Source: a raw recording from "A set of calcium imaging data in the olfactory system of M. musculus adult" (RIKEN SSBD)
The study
In vivo two-photon GCaMP imaging of the adult mouse olfactory system (sensory neuron cell bodies, their axon terminals in glomeruli, and mitral/tufted cells), comparing activity during nasal airflow and during odors at several dilutions.

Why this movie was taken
It is one of several similar octylamine 1:100 recordings, not selected for what it shows, so it may be uneventful. A living, tracheotomized mouse expresses the calcium sensor GCaMP3 in mitral/tufted cells (dendrites in glomeruli, inferred). Odor name and dilution are inferred from a file label. Exposure lasts 12 s; onset at about 55 s is inferred, not recorded. Artificial sniffing, about 0.6 s per cycle (inferred); no breathing trace. Both panels show the same 509 x 24 µm strip, enlarged 3x (0.66 µm per displayed pixel). Top: fluorescence, gray, lightly smoothed. Bottom: dF/F against the mean of 48-53 s, 4 µm blur, detector offset not subtracted: black no change, red +30%, yellow +80%, white +150% or more, blue -25%, cyan -50%. The 264 frames are 0.106 s apart, each the mean of 3 scans, covering 48.0-75.9 s of an 81 s recording. No motion or bleaching correction; the narrow strip cuts structures off.

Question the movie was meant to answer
Does mitral/tufted fluorescence change around the odor period, where along the strip, in which direction, and with what timing, including any relation to the sniff cycle?

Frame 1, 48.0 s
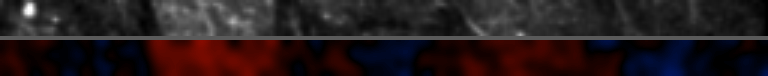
Mitral and tufted cells, the output neurons of the olfactory bulb, are being filmed through GCaMP3, which brightens as calcium enters active dendrites. Each sends a branched apical tuft into a glomerulus, where it receives glutamate from sensory axons that share one odorant receptor. Local interneurons restrain both sides, so an odor can excite some glomeruli and suppress others. Nasal airflow itself can also drive sensory neurons, partly mechanically, as other work reports (PMC7378796), so in this tracheotomized mouse artificial sniffing may pace the bulb before any odor arrives. The experiment asks how octylamine, expected near 55 s, changes that ongoing activity.

No odor should be present yet, but the bulb is not silent. A roughly 90 µm patch of bright, fibrous neuropil, glomerular in size and probably one glomerulus's dendritic tufts, sits about 10-12% above its own 48-53 s mean, with a fairly sharp border. A dimmer patch of similar width further along is raised by about 5-7%, while neighbouring tissue is near or slightly below its mean. Detector offset is left in, so true fractional changes are probably larger. Because this moment belongs to the reference window, the first glomerulus's activity must dip below this level within it. A sniff-locked peak is plausible, but spontaneous fluctuation or drift could look the same in one frame. The compact bright spot near one end is possibly a cell body.

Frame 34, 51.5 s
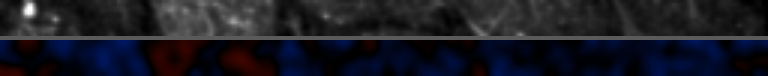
Before any odor is expected, the output dendrites of two glomeruli already follow a regular rhythm of about 0.60 s, which matches the inferred artificial sniff cycle. The first glomerulus crests near 48.6, 49.2, 49.8, 50.4 and 51.0 s, swinging from about 10% above to 10% below its mean. The dimmer patch, also about 90 µm wide and probably a second glomerulus, swings roughly half as far at the same pace and crests almost together with it, trailing by about 0.03 s on average. Both also wander slowly by a few percent, so one crest can look larger than the next.

Tissue just beside the first glomerulus shows only a faint ripple and the territory beyond it almost none. That contrast, with fibres holding their places, makes tissue motion an unlikely cause. Airflow-driven sensory input with each inhalation is the likeliest drive, though no airflow trace confirms it. In other work, dendrites sharing a glomerulus are synchronised by common sensory input, gap junctions and glutamate spillover, which would fit each patch brightening as a unit. At 51.5 s most of the strip sits slightly low, partly because of where this instant falls in the cycle.

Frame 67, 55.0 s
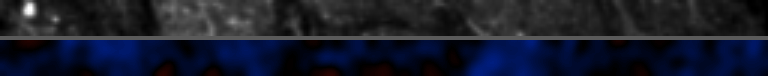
The bulb keeps its sniff-paced rhythm up to the expected odor onset, and no odor response is visible yet. The first glomerulus crests about 10% above its mean near 52.2, 52.8, 53.4, 54.0 and 54.6 s and falls to about 10% below between crests, so its highs and lows in single views are phases of one 0.60 s cycle rather than separate events. The dimmer second glomerulus, about 120 µm beyond it, keeps the same pace while its cycle average sags by about 5% near 52 s and then returns. Past that, another territory drifts up by only about 5% near 53 s without following the cycle, possibly a third glomerulus whose receptors airflow barely drives.

The unequal depth of the rhythm from glomerulus to glomerulus, while fibres hold their places, argues against focus or tissue motion and suggests that receptor types differ in airflow sensitivity. Each low phase could be active inhibition by local interneurons or simply the pause between inhalations; calcium cannot separate them. At 55.0 s both rhythmic glomeruli are near a trough, so a brightening of about 20% over the next 0.3 s would be the ordinary next crest rather than octylamine.

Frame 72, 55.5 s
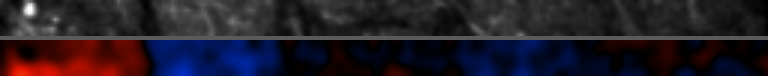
The output dendrites in a previously quiet territory beside the first glomerulus switch on abruptly, the first candidate octylamine response. This territory, about 95 µm wide and probably another glomerulus, rippled by only about 5% before; at 55.5 s it reaches about 15% above its mean, with patches near 25%, exceeding its earlier swings. The rise stops sharply at the dark gap separating the two, as expected if receptor-matched sensory axons excite one glomerulus. The timing fits the inferred onset, but a single frame cannot separate odor from a strong airflow-driven event.

The first glomerulus meanwhile passes through its usual sniff cycle, cresting about 11% up near 55.2 s and falling to about 10% below by 55.5 s. That fall is as quick and as deep as those in earlier cycles, so it needs neither inhibition nor tissue motion, and no suppression can yet be claimed. The bright spot barely changes inside the active territory; if it is a cell body, it shows no matching calcium rise.

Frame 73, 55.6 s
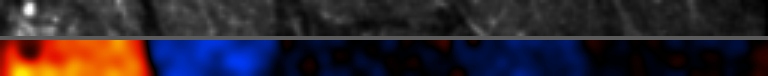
The octylamine-candidate glomerulus is still recruiting calcium steeply. Its output dendrites climb within one frame (about 0.1 s) from about 15% to 45% above their mean, with patches near 65%, well beyond any earlier swing in the strip. Nearly the whole territory rises together and still stops at the dark gap, and its fibres brighten in place, so tissue motion is an unlikely cause. Common sensory glutamate input, probably amplified by dendritic spikes and voltage-gated calcium channels, would fit this. GCaMP3 responds slowly, so the calcium itself probably rose faster.

The first glomerulus reaches about 16% below its mean, just under the lowest trough of its earlier sniff cycles (about 13%). This may be the first sign of real suppression, and it comes at the same time as its neighbour's rise to within about 0.1 s, so lateral inhibition is possible but the order cannot be told. The dimmer territory further along stays inside its ordinary low phase. The bright spot rises only slightly, by about as much as blur from its surroundings could add. One rise cannot yet separate odor from a strong sniff.

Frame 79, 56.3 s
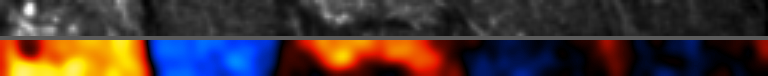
The bulb now responds in opposite directions along the strip, which makes octylamine the likeliest cause. Output dendrites of the first responder crest near 55.8 s, about 80% above their mean on average and near 100% in patches, dip to about 60% at 56.2 s and are rising again by 56.3 s. A second territory about 100 µm wide, beyond the first glomerulus, begins rising at 55.7 s, some 0.2 s later. It is probably another glomerulus, perhaps with weaker or slower receptor input.

This second responder climbs in two steps: to about 30% by 55.9-56.0 s, a slight sag, then to about 45-65% at 56.3 s. Both responders therefore follow the 0.60 s rhythm seen before odor, as expected if each inhalation delivers a fresh dose.

Between them, the first glomerulus sinks smoothly to about 28% below its mean, and the crest due near 55.8 s never comes. Its sniff-paced calcium has been switched off, not merely lowered. Lateral inhibition from the active neighbours could do this, but so could a loss of airflow-driven excitation. In another study, suppressed mitral/tufted calcium nearly always came with reduced glutamate input (PMC8059884), which favours lost input.

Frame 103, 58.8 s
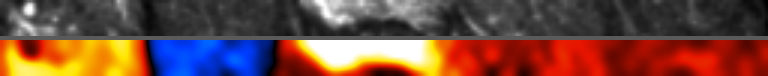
Octylamine-candidate excitation is now sustained in two glomeruli, with weaker, later recruitment spreading along the far strip. Output dendrites of the second responder jump from about half above their mean to at least 150% by 56.7 s. This glomerulus therefore responds later but more strongly, so my suggestion of weaker input was wrong; successive sniffs may have summed before dendritic spiking amplified the response. Its ratio map stays at the display ceiling, but the fluorescence beneath crests near 57.1-57.5 s and is already easing by 58.8 s, with a sniff-paced ripple on top.

The first responder is strongly sniff-modulated, swinging between about 45% and 78% above its mean and dipping every 0.6 s. Beyond the second responder, the nearer far-strip territory keeps the same rhythm while its cycle average climbs from about zero at 57 s to about 15%, cresting near 24% at 58.8 s. The tissue at the very end rises separately and smoothly from about 58 s to about 20%. The far rise may be weak glomerular input or diffuse dendritic activity.

The first glomerulus stays about 25% low and nearly flat, its sniff ripple cut from roughly 20% to 1-2%. That argues against a strip-wide drift and fits continuing inhibition or withdrawn excitation, confined to this glomerulus.

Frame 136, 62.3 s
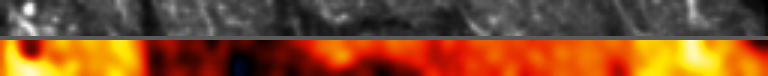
The bulb's response is being reshaped while octylamine is presumably still present (to about 67 s). The second responder's output dendrites adapt, falling from at least 150% above their mean to about 100-120% at 60.5 s and 40-60% by 62.3 s. The first responder still swings between about 40% and 75% with each sniff, so bleaching or lost odor delivery is unlikely to explain the fall. Receptor desensitization, reduced transmitter release or growing interneuron inhibition could each act on that glomerulus alone. Another study found both adapting and facilitating glutamate input among glomeruli (PMC8059884), so the time course may be set largely at the sensory terminals.

The first glomerulus loses its suppression over the same interval, its cycle average rising from about 25% below its mean to near it by 61 s and about 10% above by 62 s. Its sniff ripple returns too, to about half its pre-odor depth, so sniff-driven excitation is reaching these dendrites again. Recovery starts near 58.9 s, while the second responder is still strongly active, so a fading neighbour may help but need not be the trigger.

The far strip climbs to about 35-45%. At its end, a territory about 75-85 µm wide becomes distinct by 60.5 s and reaches 60-110%, brightest along one process, with its own sniff-paced steps. The broad rise therefore includes a probable late-recruited glomerulus.

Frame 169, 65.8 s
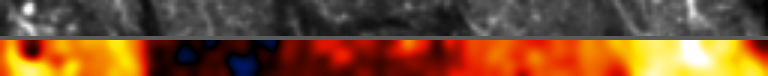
Octylamine-candidate activity keeps moving between glomeruli, while the odor is presumably still on. The second responder's output dendrites adapt further, from 40-60% above their mean to about 20-30%, with part of the territory near its mean. Most of that fall is over by about 63.5 s. Meanwhile the late-recruited end glomerulus keeps climbing, to a little over 100%, with its bright process reaching the display ceiling, and the far strip's cycle average grows from about 40% to 50%. The first responder holds a cycle average near 60%. Such divergence points to glomerulus-specific adaptation and slow recruitment rather than a general loss of odor or sensor.

The whole strip is now paced by sniffing, but not in unison. The first responder crests about 0.1 s before the first glomerulus in each cycle, although it trailed by about 0.05 s before odor, while the second responder and end glomerulus crest about 0.2 s after it. Different receptor latencies, interneuron timing or dendritic dynamics could set these phases, which could carry odor information alongside response strength.

The first glomerulus has its full rhythm back, swinging about 20% from crest to trough around an average 10-20% above its mean. Its high and low views are crests and troughs, and the 65.8 s view, near its mean, is a trough. Suppression has ended here, perhaps even overshot, without returning.

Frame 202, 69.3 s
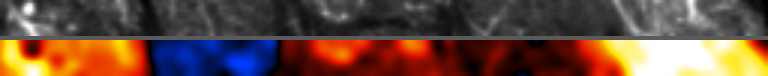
The bulb switches state abruptly between 67.5 and 68.2 s, after little change since 65.8 s. This is about 12.1-12.2 s after the first response, matching the 12 s exposure, and is probably an octylamine offset response, though offset timing is only inferred.

The far-strip territory just before the end glomerulus collapses from 45-65% to about 10%. It falls together across roughly 75 µm, so it is probably a glomerulus losing excitation, not the diffuse activity I suggested; one slanting process stays raised longer. The end glomerulus instead jumps from about 110% to the display ceiling over much of its width, and the first glomerulus drops from about 10% above its mean to about 15% below, roughly half its earlier suppression. Opposite changes with fibres in place argue against focus drift.

The first responder keeps its level, near 60%, but its sniff rhythm shrinks from about 30% peak to trough to about 10%. Its excitation is becoming tonic: odor removal has ended the sniff-by-sniff drive without ending activity. The end glomerulus and the far strip lose most of their ripple as well. Disinhibition could boost the end glomerulus, and its output could recruit inhibition onto the first, but a valve-related airflow change could also act here. The second responder dips almost to its mean near 68.4 s, then patchily recovers to about 30-50% by 69.3 s.

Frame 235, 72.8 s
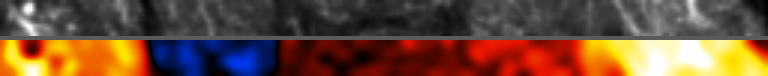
After the probable odor offset, the bulb keeps reorganising instead of returning to its pre-odor state. The second responder's output dendrites rebound to about 55% above their mean on average, 60-85% in patches, then fall to within about 20% of it by 72.8 s. The rebound comes as crests about 0.6 s apart, near 69.9, 70.5, 71.1 and 71.7 s, so sniffing continues and each cycle still re-excites this glomerulus. Part of the territory barely joins in, perhaps because its tufts differ in excitability or inhibition.

The first responder does the opposite, staying near 60-65% while its sniff ripple fades to about 5%. Since its neighbours remain rhythmic, its flat activity is not explained by a halt in sniffing. Other work describes glutamate input that is tonic rather than breathing-coupled in some glomeruli (PMC8059884), and odor that clears slowly from the nose (PMC6597857). Octylamine lingering in the mucus, prolonged receptor signalling or recurrent dendritic excitation could therefore sustain it and the end glomerulus, which stays strongly active.

The far-strip glomerulus recovers gradually from about 10% to 20-28%, so its collapse was not a lasting loss of drive. The first glomerulus stays mildly suppressed, easing from about 13% to 5-8% below its mean while the second responder is raised and returning to about 10-12% as it fades. Changes this small say little about either driving the other.

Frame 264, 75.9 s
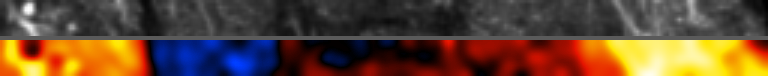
The bulb is relaxing slowly and unevenly, still far from its pre-odor state about 8 s after the inferred octylamine offset. The end glomerulus's output dendrites ease from patches at the display ceiling to roughly 100-110% above their mean, and the far-strip glomerulus stays near 20%, close to its recovered level. The second responder settles around its mean, slightly below it in places, so its excitation has essentially ended. The first responder barely moves, at about 50-60%, which makes strip-wide bleaching or drift an unlikely cause of these declines.

The first glomerulus stays mildly suppressed, its average sinking from about 10% to about 15% below its mean. With the second responder near baseline, that suppression does not need its activity. Interneurons driven by the first responder or other glomeruli could maintain it, as could reduced sensory input.

Sniffing still paces part of the strip: the far glomerulus ripples at nearly its pre-odor depth and the suppressed one at about a quarter of it, while the first responder and end glomerulus stay nearly flat. Over the movie, excitation, suppression and sniff-locked modulation were each glomerulus-specific and staggered in time; the rhythm matches the inferred 0.6 s cycle, although no airflow trace ties it to a phase of inhalation.

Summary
Mitral and tufted cells gather receptor-specific input through dendritic tufts in glomeruli, while interneurons shape their output. GCaMP3 reports dendritic calcium, not inhibition itself. Before odor (48-55 s), two probable glomeruli pulsed every 0.60 s, by about 20% and 10% peak to trough, probably driven by sniffed air. At 55.5 s the first responder switched on, averaging 80% above its mean near 55.8 s and pulsing with each sniff. A second began at 55.7 s and reached at least 150% by 56.7 s, while the first glomerulus between them sank to about 28% below its mean and lost its rhythm. The second responder then adapted, falling to 40-60% by 62.3 s, as the suppressed glomerulus recovered its level and rhythm and an end glomerulus was slowly recruited. At 67.5-68.2 s, near the inferred offset, the far-strip glomerulus collapsed, the end glomerulus jumped, the first was suppressed again by about 15%, and the first responder kept its level but largely lost its rhythm. The second responder rebounded for about 3 s. By 75.9 s it was near its mean, but the first responder and end glomerulus remained strongly active.

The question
Largely answered. Fluorescence changes around the inferred odor period, in both directions and by territory. At 55.5 s the first responder, at the bright-spot end, rises abruptly; its neighbour falls below its ordinary sniff troughs from 55.6 s. At 58.8 s the second responder, near mid-strip, is at the display ceiling and the first glomerulus is clearly suppressed. At 65.8 s the far strip and end glomerulus are raised while the second responder has largely adapted; 75.9 s shows persistent excitation and suppression. Three other octylamine recordings of this strip repeat the same sequence, including the switch about 12.1-12.2 s after onset, so it is stimulus-linked rather than spontaneous. No blank or air-only trial was available, so a valve effect is not excluded.

A 0.60 s rhythm matching the inferred sniff runs through the movie. In all four recordings the first response crosses 30% about 0.37-0.39 s after a crest of the pre-odor rhythm, so odor arrival or response onset is locked to the cycle. During odor, the first responder crests about 0.1 s before the first glomerulus and the second responder and end glomerulus about 0.2 s after it. Tissue motion at this rhythm is negligible. Without an airflow trace, the phases cannot be assigned to inhalation or exhalation.

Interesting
1. Glomeruli follow different time courses and different sniff phases: the second responder adapts within seconds, the first persists, the end glomerulus builds late, and their crests are spread over about 0.3 s. The first responder moves from trailing the first glomerulus by about 0.05 s before odor to leading it by 0.1 s. Receptor affinity, presynaptic control or local inhibition could each contribute. The differences repeat across trials; the mechanism is unknown. An airflow trace, several dilutions, and imaging sensory terminals and output dendrites together would separate input from bulb processing.

2. Suppression of the first glomerulus erases its airflow rhythm, then both level and rhythm return while odor should still be on. Recovery starts near 58.9 s with the second responder still strongly active, and a milder suppression outlasts that neighbour's excitation at 75.9 s. Other glomeruli may drive it, or its airflow-driven input may fall, as another study found for most suppressed glomeruli (PMC8059884). I am confident of the loss of rhythm, unsure of the cause. Glutamate imaging, local GABA receptor block and silencing chosen glomeruli would help.

3. Around 67.5-68.2 s, territories change abruptly in opposite directions, and the first responder goes from sniff-paced to nearly tonic activity at an unchanged level while its neighbours keep some rhythm. This could be an offset response with odor lingering in the mucus, prolonged receptor signalling, or a valve artifact. The change is clear and repeats across trials; its link to offset rests on matching the 12 s exposure. Recorded odor concentration, blank valve switches and varied odor durations would test it.

